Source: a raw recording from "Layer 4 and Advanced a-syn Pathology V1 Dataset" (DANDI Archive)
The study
Alpha-synuclein preformed fibrils, which seed Lewy-like aggregates, were injected into mouse primary visual cortex (V1). Neuronal calcium was then imaged in vivo over months to follow activity in layer 4 and, in another mouse line, at an advanced stage of pathology.

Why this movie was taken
It is one of many runs, with visual stimulation or spontaneous activity. This one is labelled DG, read as drifting gratings; stimulus times are not stored. Live Scnn1a-Cre:GCaMP8s mouse 1155, V1, 4 months after injection; whether it received fibrils or was a control is not stated. Two-photon imaging of GCaMP8s, mainly in layer 4 excitatory neurons, brighter when they fire; it does not label aggregates. Left: fluorescence. Right: dF/F in the same field, against each pixel's 30th percentile in this clip, 0% (black) to +110% (white); fine speckle is noise, embossed edges are tissue motion. A 59.6 s excerpt (raw frames 825-1424 of 1500, 10 Hz), 4 raw frames averaged per movie frame (0.4 s), 150 frames, rigidly aligned and smoothed. Bleaching not corrected. Scale not recorded; orientation may be rotated or mirrored.

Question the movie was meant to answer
Which labelled cells, if any, change in fluorescence during the run, when, and is any change shared between cells?

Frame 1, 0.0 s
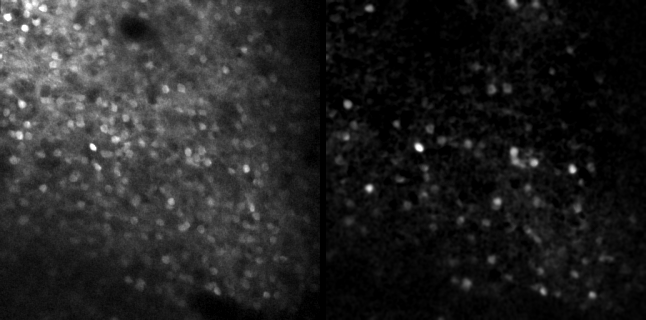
These are layer 4 excitatory neurons of mouse V1, which normally receive visual input from the thalamus (dLGN), amplify it through connections with one another, and pass it to layer 2/3. When one fires, calcium enters through voltage-gated channels and GCaMP8s brightens within tens of milliseconds, then dims as calcium is cleared, so each 0.4 s frame sums over spikes. Drifting gratings should recruit cells tuned to the direction shown, and the run asks whether that activity is sparse or shared four months after injection. Aggregates are unlabelled and the treatment is unknown, so pathology cannot be read from it.

The network is already partly active. A few dozen scattered somata stand above their own baselines while most labelled cells stay near theirs. One oval cell is strongest, and a small cluster to one side of it is raised together, which could reflect common drive or chance. Two moderately active neighbours show dim centres, as expected when the indicator is kept out of the nucleus. The surrounding neuropil is nearly flat in dF/F, arguing against a field-wide surge now. Resting fluorescence is uneven, probably from expression, depth or illumination, and the dark round gap is probably a blood vessel. The excerpt starts mid-run, so when these cells began firing is unseen.

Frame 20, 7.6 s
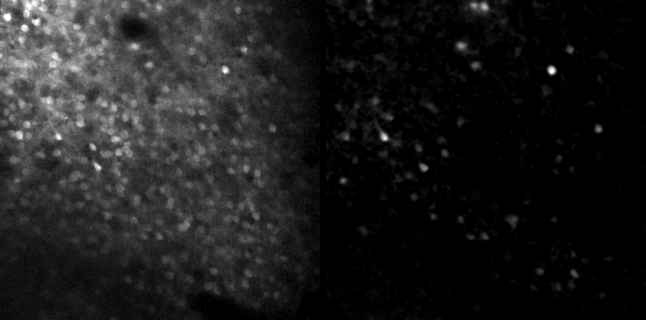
The active set turns over within a few seconds: one group of layer 4 neurons stops firing and lets its calcium clear while a mostly different group takes over. The oval cell stays strong to about 2.4 s, then fades to near baseline. The small cluster dims together over the same period, which makes shared drive more likely than a single snapshot did, but does not prove it. A cell far from both jumps between 2.4 and 2.8 s, peaks by 3.2 s and is still bright at 7.6 s, longer than GCaMP8s decay alone would allow, so it is probably still firing; so abrupt a start suggests a burst. A far-edge neuron switches on at 5.2-5.6 s. A cell by the vessel and one with a visible process, probably a dendrite, build more slowly.

Such a handover would fit a change of grating direction, but stimulus times are unknown. The neuropil lifts by 10-17% at 1.2 s and dips by a similar amount at 4.0 s, nearly evenly across the field and even over the vessel. Shared input, changing blood absorption or an illumination change could do this.

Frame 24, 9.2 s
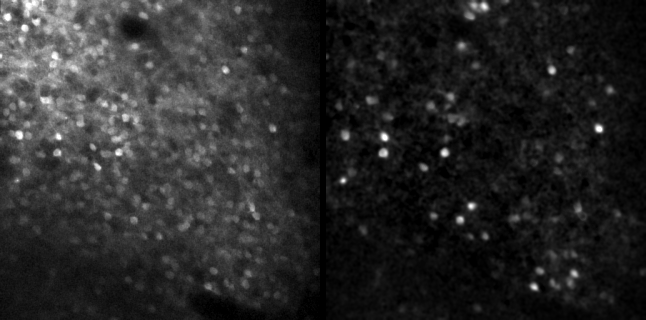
Layer 4 recruits a new set of neurons almost together, while part of the earlier set keeps firing. Between 8.0 and 8.4 s several widely separated cells brighten: one near the far edge climbs from moderate to strong and stays there, another mid-field does the same, and one just below the cell with the process switches on and is stronger still by 9.2 s. A neighbouring pair builds more gradually. Onsets within about half a second in cells so far apart suggest common input, perhaps a grating onset or an arousal change, with recurrent excitation helping to sustain them; neither cause can be tested here.

The neuropil also rises field-wide from 8.0 s, consistent with shared axonal and dendritic activity, though a focus or illumination shift could contribute. That alone would not brighten single somata so selectively. The isolated cell active since about 2.8 s dims only gradually, so its firing is probably tapering rather than stopping abruptly.

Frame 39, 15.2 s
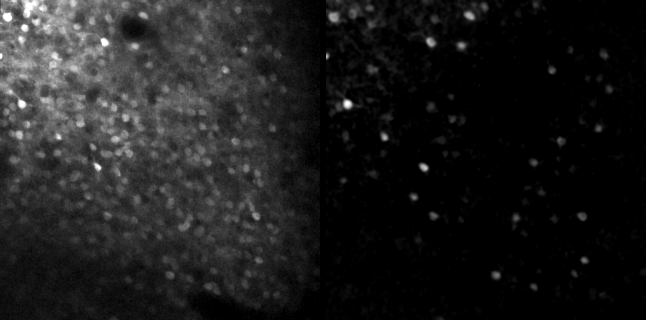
Layer 4's shared burst breaks up into staggered, individual responses. Most of the cells that were strong at 9.2 s have dimmed by 10.4 s, including several mid-field cells and much of the far cluster, so their firing probably dropped together as calcium cleared. The cell near the far edge stays strong to about 13.2 s before fading. An elongated neuron brightens by 10.4 s and holds to 15.2 s, well past indicator decay, so it is probably still firing.

Later recruits start at different times: the cell beside the vessel rises by 11.2 s, another peaks near 12.0 s and fades by 14.4 s, and two more climb to their strongest at 15.2 s. Differences in tuning or local recurrent input could produce this spread.

At 15.2 s neuropil falls across the whole field, but least in the brightest corner, which stays several percent above baseline while the rest drops just below it. So uneven a fall is not simply dimmer illumination; less shared axonal and dendritic activity, with some remaining in that corner, fits better, although a slight tilt in focus is possible. The somata active then still stand clear of their surroundings, so they had not fallen silent.

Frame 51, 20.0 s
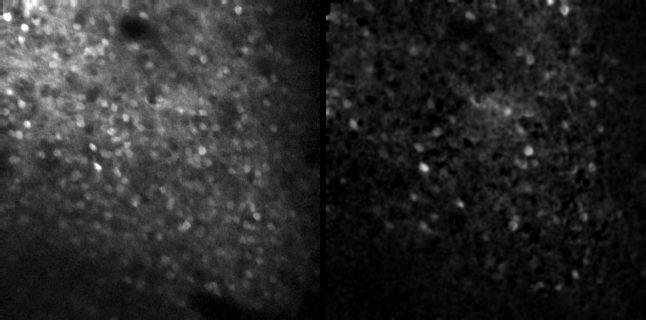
Layer 4's active set shuts down together, and then the tissue probably moves. At first firing still passes between cells: one mid-field neuron, already weakly active, fires again from 16.0 s and peaks at 16.8-17.6 s. Some distance away, a neuron switches on at 17.6 s beside a neighbour that had been raised since about 15.6 s, so the two did not start together, although both dim by 19.6 s. The cell beside the vessel peaks at about 16.0-17.6 s, then declines.

From 18.0 s the decline becomes general. Of 18 neurons standing well above their surroundings then, 14 lose more than half of that signal by 19.6 s, while neuropil barely changes and the resting cells keep their places. A shared loss of drive, such as a stimulus ending or a change of state, fits better than separate decays. One oval neuron keeps most of its signal, so it is probably firing repeatedly.

At 20.0 s many somata show dark, embossed surrounds, and a diffuse patch with a thin process appears mid-field. Local dendritic or axonal calcium could produce it, but a depth shift exposing other neurites is at least as likely. Locomotion could cause such movement and also raises visual responses in V1 in other studies (PMC5030095), but behaviour is not recorded here.

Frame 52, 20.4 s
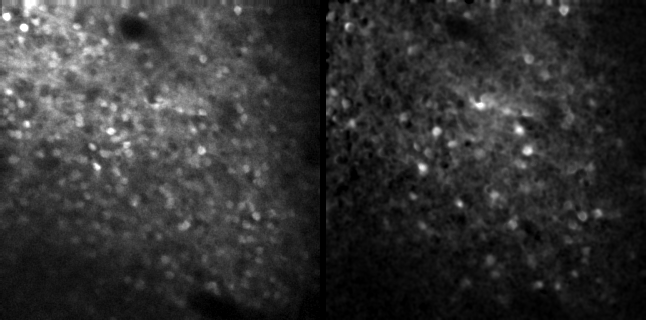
Layer 4 tissue is probably still displaced, so genuine firing is mixed with a change in which cells lie in focus. Two mid-field neurons stay strong and hold their positions through the shift, so their elevated calcium is the most secure signal here. Two others, already faint at 20.0 s, brighten sharply in place, and a smaller soma near one of them appears. Fast spike-driven calcium entry could do this within 0.4 s, but so could a slightly different depth cutting through them better. The soma at the end of the diffuse patch becomes dimmer and blurred, which suits a focus change.

The patch itself persists and strengthens, brightest where it cups a small dark gap that may be a capillary. Active dendrites or axons could produce it, yet neurites moving into the plane beside a vessel remain at least as likely. Neuropil lifts broadly too, while many resting somata look softer. Arousal or locomotion could link movement and activity, but persistence after the tissue settles is needed to separate them.

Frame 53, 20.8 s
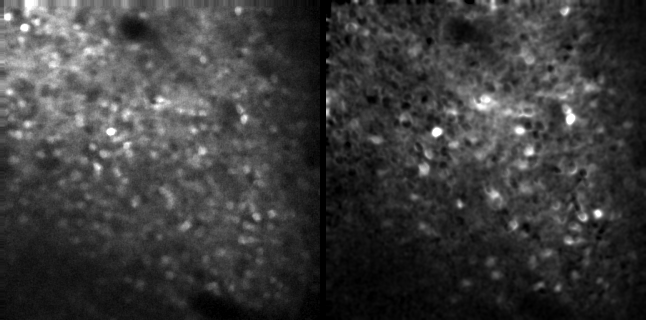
Layer 4 adds real firing on top of continuing tissue displacement. About thirteen neurons step up together between 20.4 and 20.8 s. The clearest newcomer, only a faint ring at 20.4 s, now saturates the dF/F scale in the same place, with a weaker neighbour touching it. Spike-driven calcium entry can do this within 0.4 s. The neighbour could share its input, be coupled to it, or simply have moved into the plane. A distant neuron near the far edge also more than doubles its rise and saturates in place, and one mid-field cell stays very bright. So many steps at once in separate places make shared activity likely, perhaps from arousal or a stimulus, though some cells may have moved into the plane.

The focus has not recovered: edges are embossed, and bright cells at one side soften in raw fluorescence. The dark, soma-sized holes are not in themselves a sign of lost cells, because the fluorescence in them is still above its own baseline and has only risen less than the surrounding neuropil, as quiet somata would. Two neurons that were bright at 20.4 s dim slightly or blur, so they may not have stopped firing. Beside the diffuse patch, a round soma now appears, which suits either a cell entering focus or one starting to fire within active neuropil.

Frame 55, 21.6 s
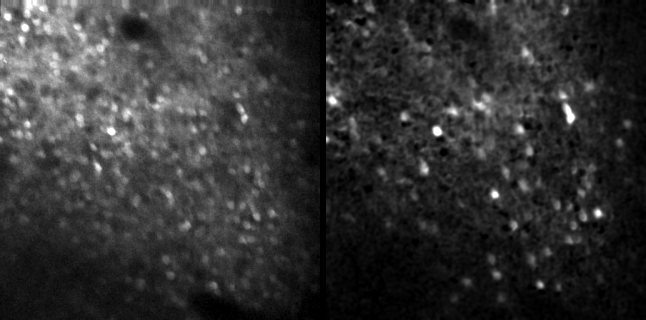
Layer 4's shared neuropil signal reaches its highest level so far and then starts to subside, leaving a few neurons strongly active. Neuropil peaks at 21.2 s, roughly a quarter above baseline in the brightest corner and about two-fifths above it mid-field and on the far side; that unevenness argues against a simple illumination change. The weaker neuron of the touching pair climbs to saturation by 21.2 s, and both stay close to it at 21.6 s. A sequential rise that outlasts several frames favours firing over a brief slip into focus. Shared input or mutual excitation could link them, though fluorescence spilling over from the brighter cell may exaggerate the match. A third soma just beyond them peaks at 21.2 s and then weakens. The long-active mid-field cell and the far-edge neuron hold steady, so their firing probably continues.

By 21.6 s neuropil falls across the field, and the diffuse patch and its round soma fade. At the same time many somata reappear crisply in raw fluorescence in the brightest corner, so the plane is probably shifting back, although many cells are stretched along one direction, showing that the tissue is still moving. Part of the dimming of two mid-field cells may therefore be focus rather than quieting. One lower mid-field neuron sharpens from a blur into a compact, bright soma, which suits refocusing or new firing.

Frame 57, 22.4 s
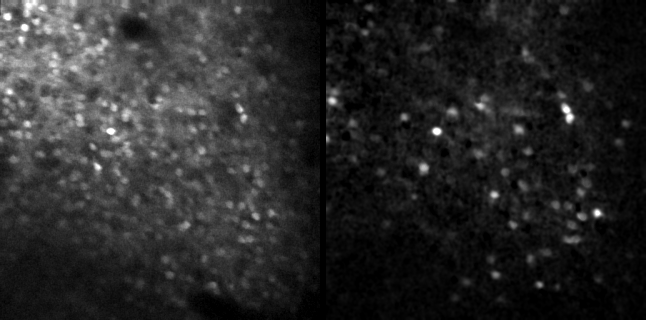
Layer 4 is left with a sparse set of active neurons as the shared neuropil signal drains away and the tissue probably settles. At 22.0 s motion edging remains, but by 22.4 s the stretched somata are rounder and the dF/F background is much flatter. The long-active mid-field cell, the touching pair and the far-edge neuron all remain bright through this, which makes real, probably continuing, firing the best explanation. The pair now separates into two distinct bright somata, so spillover alone cannot explain their match; shared input or mutual excitation remains possible.

Other cells decline at their own pace. The compact lower mid-field neuron dims stepwise, and the third soma beyond the pair keeps fading, consistent with calcium clearance after less firing. The diffuse patch shrinks to a small remnant beside its dark gap. Its loss as the tissue steadies favours displaced neurites for much of that signal, although falling axonal and dendritic calcium could contribute.

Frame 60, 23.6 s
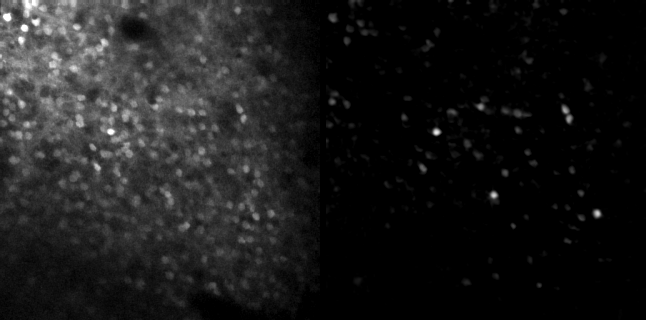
Layer 4 quiets to a few independently active neurons as the shared neuropil signal falls away. The touching pair stays saturated to 22.8 s, then both cells dim together through 23.6 s. Their parallel decline strengthens the case for shared input or mutual excitation, and probably reflects calcium clearing after their firing drops. The long-active mid-field cell and the far-edge neuron remain strong, so they are probably still firing. A compact lower mid-field neuron dips at 22.8 s but is brighter at 23.2 s and still strong at 23.6 s. Renewed firing fits, although motion edging at 22.8 s means the dip may be partly focus.

By 23.6 s the neuropil sits at or below baseline almost everywhere, while somata are sharp in raw fluorescence. Less axonal and dendritic activity would do this, but so uniform a drop could also include an illumination or depth change. The fading of many weaker somata is therefore not secure evidence that each stopped firing.

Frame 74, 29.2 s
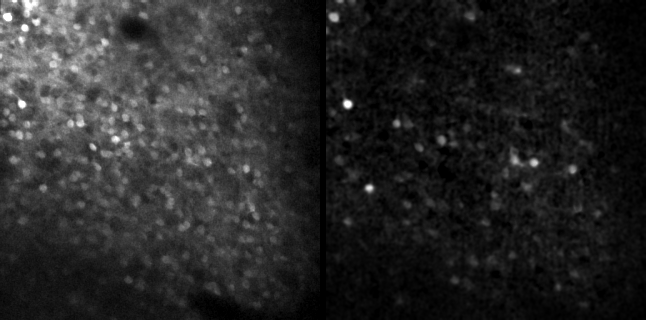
Layer 4 hands activity to another set of neurons, partly drawn from cells that fired earlier. At 24.4 s almost every cell dims with the neuropil, by about 12-16% everywhere including over the vessel, too uniform for separate calcium decays; a shared loss of background activity, blood absorption or illumination could cause it. By 25.2 s a neuron near the side edge is active again, having also fired at about 12-19 s; it stays close to saturation through 29.2 s, so it is probably firing repeatedly. A mid-field neuron active at 0.0 s rises over the same period and is strongest around 27-29 s.

Meanwhile the long-active mid-field cell fades by 27.2 s as a close neighbour brightens, and the lower mid-field and far-edge neurons decline by 28.4 s. Different tuning or a new stimulus could cause this exchange.

Neuropil lifts from 28.4 s and spreads by 29.2 s, and a second side-edge neuron, also strong in the first seconds, brightens sharply at 28.4-28.8 s. Of seven neurons clearly active at 28.4-30.8 s, five were active in the first 2.4 s, so this is a partial return of an earlier group. Many of the scattered dark holes fall on cells below their own baselines, so quiet cells in risen neuropil explain them better than lost focus. A diffuse patch beside the mid-field neuron could be active neurites or displaced ones.

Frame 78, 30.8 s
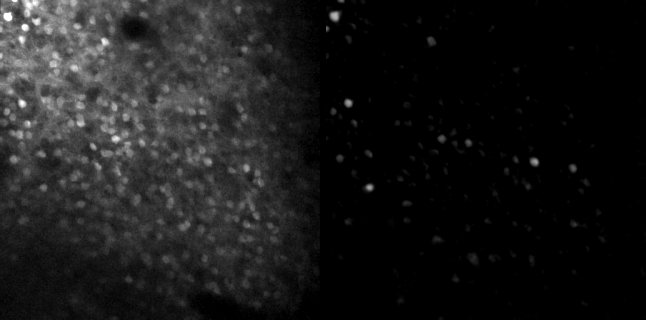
Layer 4 keeps a small core of neurons active as the broad neuropil lift collapses. The mid-field neuron beside the diffuse patch, its neighbour toward the far edge and two cells near the opposite edge remain elevated throughout, longer than one brief calcium transient would explain, so they are probably still firing. Another mid-field neuron appears by 30.0 s and holds its place to 30.8 s, and a cell near the vessel emerges over the same period. Both stand out more as the background falls, so new firing is likelier than a field-wide change, though refocusing could contribute.

The patch persists at 29.6 s, then fades stepwise and is almost gone by 30.8 s, when somata look sharper. Its loss as the tissue settles, like that of the earlier patch, favours displaced neurites, but movement-related neurite activity remains possible. Neuropil drops almost everywhere by 30.8 s, probably partly through a depth or illumination change, so the dimming of the core cells then need not mean less firing.

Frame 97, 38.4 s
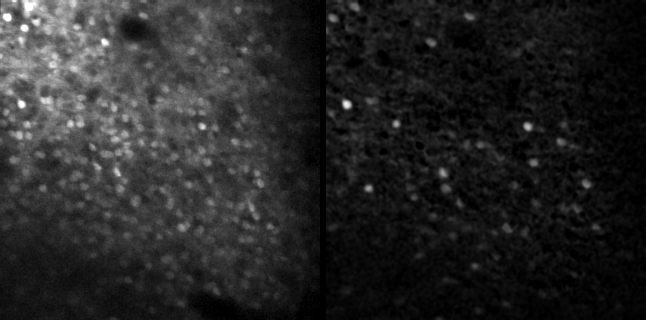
Layer 4 keeps two persistently active neurons near the side edge while new recruits join one by one. Both persistent cells saturate around 33 s and look dimmer at 36.0 s. The upper one only follows the field down, keeping its contrast with its surroundings, whereas the lower one loses part of its own signal and recovers by 37.2 s, so their firing is not identical. They far outlast GCaMP8s decay, so both are probably firing repeatedly, although the lower one weakens by 38.4 s.

An elongated mid-field neuron climbs from 33.2 s, is strongest at 34.4-36.0 s and then declines. The soma just below it appears at 34.4 s but is faint at 36.0 s, while a third nearby cell peaks at 33.2 s and again at about 36.8 s. Such mismatched timing argues against one shared drive for the three. Another neuron, toward the far side, switches on at 34.8-35.2 s while neuropil is falling, making a local response the best explanation.

Neuropil lifts again at 37.6-38.4 s, as it did near 29.2 and 33.6 s. The dark, soma-sized holes then include neurons that had fired earlier and are now below their own baselines, and the resting cells stay in place, so a depth shift is not needed to explain them. Shared input on a recurring cycle fits the lifts, although changing blood absorption could contribute.

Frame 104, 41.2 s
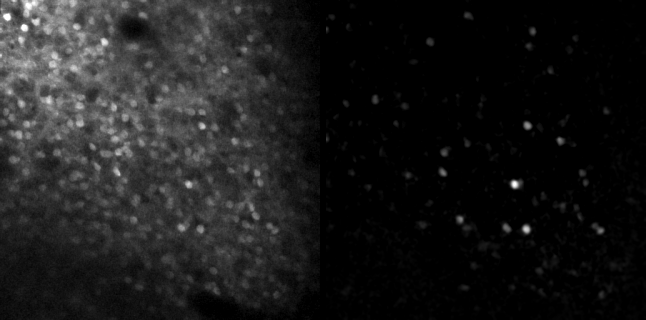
Layer 4 hands its strongest activity to a new group of neurons as the two long-active side-edge cells wind down. The upper one fades stepwise from 38.4 s and is faint by 41.2 s, as expected when firing drops and calcium clears, and the lower one nearly disappears. The elongated mid-field neuron re-brightens at 38.8 s, so it probably fired again, while a cell toward the far side flares only briefly.

A lower mid-field neuron starts climbing at 38.8 s, and another farther below it jumps at 39.6 s; both saturate by 40.0 s. The first stays very bright to 41.2 s, probably through repeated firing, whereas the second is already falling by then, which fits a shorter bout. Around 39.2-39.6 s a weaker cell beside the second and a neuron at the far edge rise too, among about six onsets close together, and a more distant one follows by 40.4 s. Neuropil around the group lifts, which suits shared local or stimulus-driven input, although neuropil also rises elsewhere at 40.0-40.4 s.

By 40.8 s neuropil drops everywhere while these somata remain bright, so their signal is their own. The field-wide drop could include an illumination or blood-absorption change, making fading in weaker cells uncertain.

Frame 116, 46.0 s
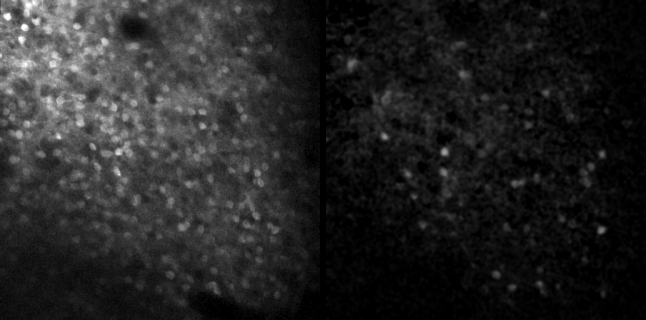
Layer 4 winds down its two strongest neurons while a smaller neighbouring set takes over. The upper of the two lower mid-field cells is still bright at 42.0 s, when the other has already lost half its peak; both dim stepwise, and by 46.0 s one is faint and the other almost lost, as expected when firing drops and calcium clears.

At 41.6-42.4 s several neurons brighten as neuropil lifts, one with a short process that is probably a dendrite. Shared input fits, but these cells soon differ: the upper cell of a close, non-touching pair dims by 43.6 s and recovers by 46.0 s, probably by firing again, whereas its partner changes less. A neuron toward the far side, weakly active before, jumps at 44.8 s, peaks at 45.2 s and remains elevated.

The near-blank dF/F at 43.6 s, 12-14% below baseline in most places, is too uniform to be separate cells falling silent. It comes about 4 s after the previous low and 8 s after the one at 35.6-36.0 s. A rhythm of about 4 s also appears in other grating runs of this dataset but not in two spontaneous runs, so a stimulus-locked rise and fall of background activity is a better guess than chance focus changes, although blood absorption could follow the same cycle. Neuropil lifts again by 46.0 s with diffuse patches, while resting cells match their usual pattern closely. Several of the deepest holes mark neurons that fired strongly earlier and are now quiet, so displacement is not needed.

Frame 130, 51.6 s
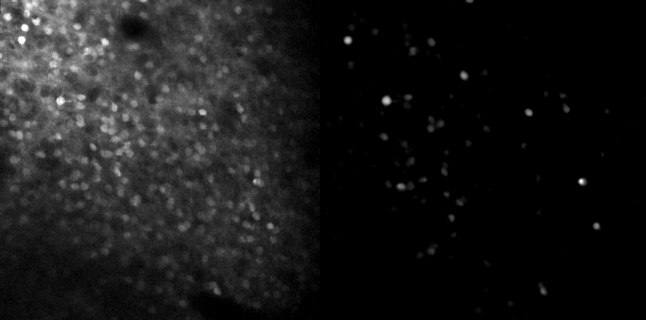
Layer 4 recruits a broad set of neurons in staggered fashion, then narrows to a few strong cells. Many somata lift with the neuropil by 46.8 s, but two side-edge neurons climb further by 48.0 s, when neuropil is lower, so their firing is more secure. Both stay bright to 49.6 s and then fade. A far-edge neuron and a close pair beyond it strengthen by 48.8 s, and two more cells flare at 49.2 s; this spread favours differing tuning or local recurrent drive over one shared trigger.

As neuropil collapses at 50.8-51.6 s, one soma with a thin process, probably a dendrite, grows brighter. It sat within the earlier diffuse patch, which has resolved into separate cells, so new firing combined with better focus is likely. A neuron nearer the vessel surges at 50.4 s after dimming, probably a second bout. The far-edge cell persists, while one of the pair disappears.

The near-blank background at 51.6 s follows the one at 43.6 s by 8 s, with a shallower low at 47.6 s between them, so it continues the roughly 4 s rise and fall. It is again nearly uniform, about 9-15% below baseline over the tissue and the vessel, so weaker cells need not have fallen silent separately.

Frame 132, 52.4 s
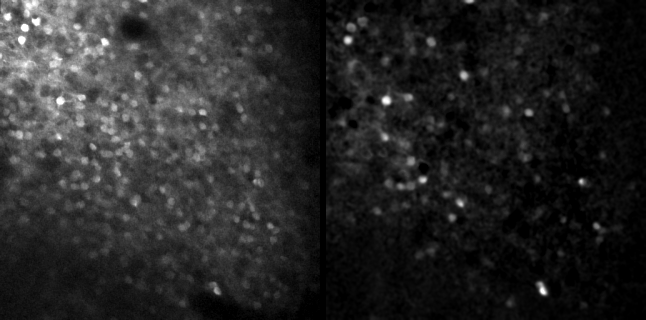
Layer 4 strengthens a few neurons just as the field-wide signal returns. An elongated, two-lobed signal beside the dark gap at the lower edge, perhaps two touching cells, has been building since about 49 s; it strengthens at 52.0 s while nearby neuropil is still low, then saturates by 52.4 s. A small mid-field soma climbs over the same steps. Rising before the main neuropil lift makes firing likelier in both. The sharp dark hole beside the small soma is the oval neuron that was active for much of the first 24 s, now below its own baseline, so it marks a quiet cell and does not by itself show better focus.

The soma with the thin process stays bright, so its calcium remains high and it is probably still firing. Two neurons toward the far edge weaken while the background rises, which fits calcium clearing.

By 52.4 s neuropil lifts almost everywhere, as it has at about 4 s intervals. Shared input could contribute, and the other deep holes likewise fall mainly on neurons that fired earlier, so displacement is not needed to explain them. Such a quick return also supports the view that the near-blank 51.6 s was not true network silence.

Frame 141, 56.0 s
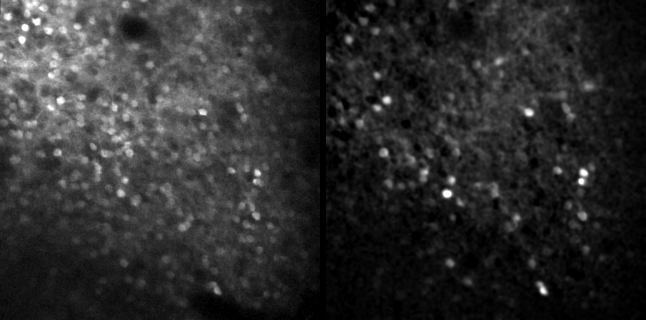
Layer 4 recruits a new set of neurons almost together, and these cells then follow separate courses. Between 54.0 and 54.4 s two neurons switch on beside a third, mid-field soma that has been active since about 49 s, a far-edge cell gains a saturated neighbour, and the two-lobed signal by the dark gap surges. Onsets this close in separate places fit shared input, perhaps a grating change, though neuropil texture shifts too, so focus may contribute.

Within the mid-field trio, the original soma fades from 54.8 s, one newcomer climbs to saturation by 55.2 s and the other weakens slightly. A depth change is unlikely to produce such divergence alone, so differing tuning or local recurrent drive is likelier. The far-edge pair stays bright to 56.0 s, probably through repeated firing, as does the two-lobed signal.

A neuron toward the far side, active since about 49 s but weaker lately, strengthens again stepwise from 54.8 s to near saturation, while one nearer the vessel fades by 54.4 s and is lost by 56.0 s. Neuropil lifts at 56.0 s on the vessel side, with streaky neurites, so shared activity there remains uncertain.

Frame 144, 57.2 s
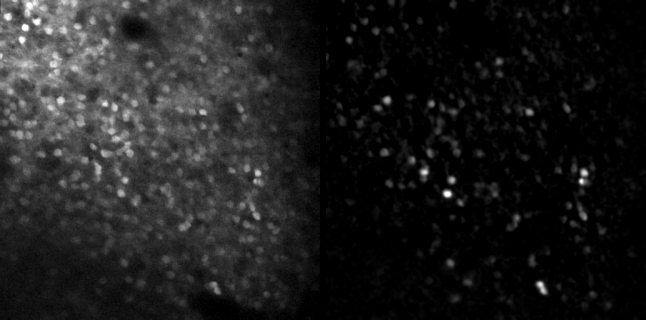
Layer 4 holds a small core of neurons active while the wider signal collapses. The saturated mid-field newcomer, its upper companion, the far-edge pair and the two-lobed signal by the dark gap all stay bright as the background falls, so their calcium is their own and firing probably continues, although the pair weakens slightly by 57.2 s. The neuron toward the far side steps down from 56.4 s, while these cells hold, as expected if its firing drops and calcium clears.

At 56.4 s a neuron on the vessel side of the trio switches on with a weaker, elongated neighbour, and another soma nearer the trio strengthens and holds. Shared input fits, but motion edging appears then too and the resting cells match their usual pattern less well, so refocusing may contribute, especially for the first two, which soon dim.

Neuropil falls from about a fifth above baseline at 56.4 s to about baseline at 57.2 s. Unlike the lows at 43.6 and 51.6 s, it does not drop clearly below baseline over most of the tissue, so the dark background here mainly marks the end of the preceding lift. Fading weaker cells may simply have lost that surrounding signal.

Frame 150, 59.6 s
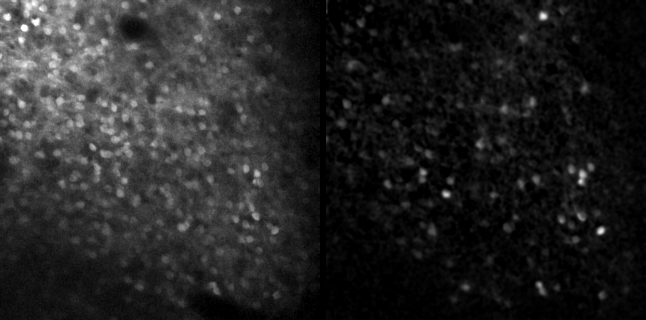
Layer 4 ends the excerpt with a few sustained but weakening neurons and staggered new recruits. A cell below the far-edge pair switches on at 57.6 s, while the neuropil is nearly blank, and climbs to saturation by 58.8 s, so local firing is the best explanation. A distant neuron near the field edge begins only at 58.8 s and is still rising at 59.6 s; that delay argues against one shared trigger.

The mid-field newcomer dims gradually, to about half of its 57.2 s signal by 59.6 s, and the far-edge pair also weakens, one cell more than the other, so firing is probably tapering rather than stopping. The soma just above the newcomer fades by 58.0 s and the two-lobed signal dims stepwise, as calcium clearance would produce.

Neuropil builds from 58.4 s to 59.2 s, most strongly in a streaky mid-field patch, then eases. Shared axonal and dendritic activity fits, but motion edging keeps a depth shift possible. Some co-activation is therefore likely across the excerpt, but sparse, cell-specific activity is the more secure finding.

